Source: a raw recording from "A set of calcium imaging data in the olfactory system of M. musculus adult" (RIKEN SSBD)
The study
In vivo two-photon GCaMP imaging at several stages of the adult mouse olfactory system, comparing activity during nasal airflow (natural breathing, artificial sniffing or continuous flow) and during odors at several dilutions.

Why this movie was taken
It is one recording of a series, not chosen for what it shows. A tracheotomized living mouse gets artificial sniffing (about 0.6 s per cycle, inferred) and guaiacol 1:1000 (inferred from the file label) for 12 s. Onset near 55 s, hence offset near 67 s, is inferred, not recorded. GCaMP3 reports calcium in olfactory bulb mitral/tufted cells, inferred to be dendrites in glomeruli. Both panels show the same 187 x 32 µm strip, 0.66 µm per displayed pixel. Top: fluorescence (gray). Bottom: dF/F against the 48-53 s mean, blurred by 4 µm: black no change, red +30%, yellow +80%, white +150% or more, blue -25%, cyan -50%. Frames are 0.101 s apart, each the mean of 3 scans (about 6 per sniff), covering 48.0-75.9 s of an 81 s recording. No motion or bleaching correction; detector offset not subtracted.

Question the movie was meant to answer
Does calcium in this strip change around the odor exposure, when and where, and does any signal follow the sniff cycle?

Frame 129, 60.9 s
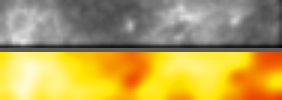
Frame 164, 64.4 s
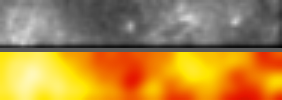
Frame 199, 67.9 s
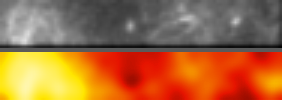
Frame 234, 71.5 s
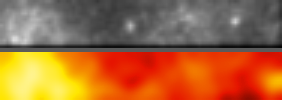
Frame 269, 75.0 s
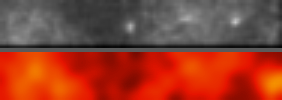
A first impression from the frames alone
A small tuft patch holds tonic calcium without sniff pulses beside a strongly pulsing glomerulus. The patch appears near 58 s, reaches about +75-85% by 60 s and stays raised, easing only to about +55% at 75 s. The adjacent glomerulus meanwhile swings roughly twofold every sniff. GCaMP3 follows the neighbour's pulses, so sensor speed alone does not explain the flat signal unless calcium handling differs. The patch keeps its place and outlines at both peaks and troughs next door, which also argues against spillover. It may be a separate glomerulus with non-pulsatile input, a tuft of another cell type, or a process that integrates across sniffs. Such a decoupling from airflow within about 20-30 µm is not explained by the background.

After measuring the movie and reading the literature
Odor-activated patch ignores sniffs beside pulsing glomerulus
In four of four repeats with one odor, a small spot at the edge of the imaged strip of mouse olfactory bulb brightens slowly and stays bright after the odor, without a consistent version of the sniff-by-sniff pulses seen in the neighboring odor-processing unit.

Each odor-processing unit of the olfactory bulb, a glomerulus, receives sensory input shaped by airflow, so its calcium often pulses with every sniff. In four of four trials with one odor, the central glomerulus pulses strongly while one small patch at the right edge of the strip shows no consistent pulse. The first reader's observation holds for this one patch.

What cannot be tested here comes first: there is no recording of its sensory input, no other sniff rate or odor, no wider view. The cause is therefore untested.

The patch reaches +81% at 60 s and remains at +58% at 75 s, lagging the central glomerulus by about 2 s in all four trials. At the 1.664-Hz sniff rhythm its modulation after 58.5 s is 0.7% of baseline in the main movie, below the 1.4% floor, against 28% centrally and 15% in the left glomerulus. Over four trials the mean pulse is zero within about 1-1.5%. An added 5% oscillation was recovered, and no equally small region in either glomerulus fell below 11%. Spillover fades to the noise floor before the patch.

Several measurements weaken a claim of perfect flatness. Trial 28 is 1.8 times its floor. During the rise in the main movie, 57-62 s, modulation is 5% against a 2.6% floor. Two trials show second-harmonic power above the floor, and one corner of the patch is near antiphase in some trials. The darker tissue above also rises with little pulse, so weak pulsing is not unique to the patch, although the patch exceeds it by +73-89% in all four trials. Row shifts of about 1 µm in the main movie and 2-3 µm in two others occur, but the profiles keep their width in the main movie. Averaging three scans would cost only about 5% of the pulse; spatial averaging of opposite phases could hide a small one.

Interpretation is split. Tonic, glomerulus-specific drive is most likely. Slow calcium remains a serious rival: a 0.6-1.0 s filter of the left glomerulus predicts almost as small a pulse, though it fits poorly, and the fit to rise and plateau predicts pulses 1.5-6 times too large. Neither 'tuft' nor 'separate glomerulus' is shown, because only about 6 µm is in view.

The source paper could not be read. PMC8059884 already reports tonic, sniff-independent glutamate input beside sniff-coupled glomeruli for the same odorant, and PMC6597857 reports excitation outlasting 4 s. What remains new is one close-range mitral/tufted calcium example, repeated four times.

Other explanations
1. Slow calcium or indicator kinetics filtering a pulsed drive (about 0.33). FOR: low-pass filtering the left glomerulus trace with tau 0.6-1.0 s, fitted over the whole response, predicts a residual pulse of 0.012-0.023 (patch observed 0.007-0.020); the patch also decays slowly. AGAINST: that fit is poor (rms 0.18-0.21); fits to 66 s give tau 0.2-0.4 s and predict 0.029-0.062, 1.5-6 times the observed value in 4/4 trials. This assumes the left glomerulus has the same drive, which is unknown.
2. Mixed phases cancelling (about 0.13). FOR: central and left signals are 80-94 degrees apart; the edge corner of the patch is near antiphase in some trials, and averaging over the patch could hide it. AGAINST: not consistent in the main movie; needs matched amplitudes.
3. Out-of-focus or odor-locked motion, edge or filter artefact (about 0.05). FOR: profile tracking shows 1-1.4 px (under 1 µm) row shift in the main movie during the odor, more than the 0.4 px from whole-image registration, and 3-4 px (2-3 µm) drift in trials 28 and 30. AGAINST: widths of the two profiles in the main movie stay at 2.8-3.1 px; the patch stays in the gray panel; the trial with least drift is as flat; pixels above rise much less.
4. Indicator saturation (about 0.03). AGAINST: the left glomerulus pulses by 0.13-0.15 at tonic dF/F 1.8-2.0 versus 1.7-1.8 in the patch.
5. Noise hiding a small pulse (about 0.01 for pulses of 5% or more after 58.5 s). Pulses of 1-2%, or brief ones during the rise, are not excluded.

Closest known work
PMC8059884 (opened in passages), nearest: glutamate sensors on M/T cells in awake mice; many glomerulus-odor pairs show tonic increases without respiratory modulation, and glomeruli responding to the same odorant show strong or no coupling (Fig. 5D); coherence with 2-Hz artificial inhalation falls with concentration (Fig. 4C). M/T calcium slow dynamics follow glutamate. Differs: glutamate rather than GCaMP3 for the coupling claim, mostly awake, other odors. Its red calcium sensor failed to follow sniffs, attributed to sensor kinetics. Left as new here: one M/T GCaMP3 example about 13 µm from strongly pulsing tissue, repeated in 4 trials.
PMC6597857 (opened in passages): 0.25-Hz artificial inhalation; M/T responses vary in latency and duration, even among sister tufted cells; excitation often outlasts 4 s and may set tonic levels. Differs: mainly single-inhalation averages.
PMC7378796 (opened in passages): 17.9% of mitral and 68.9% of tufted cells lock significantly to sniffs (awake GCaMP6f). Differs: somata, baseline.
PMC3578271 and PMC6397951 (not opened, abstracts only): odor-responsive juxtaglomerular cells near glomeruli and glomerulus-specific latencies.

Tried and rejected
Band-pass correlation alone gave r about -0.1 for the left glomerulus although it pulses strongly about 90 degrees out of phase; replaced by phase-free lock-in. A 2.49-Hz peak in a check came from how the spectral bins were searched; the clear peak is 1.664 Hz. Gap-signal subtraction gave an antiphase residue that depends on the assumed fraction. The earlier claim of at most 0.4 px drift in the main movie was withdrawn after tracking the compact profiles. The 0.1-s averaging of 3 scans cannot remove a 1.66-Hz pulse (expected loss about 5%, calculation), and the glomeruli in the same frames pulse.

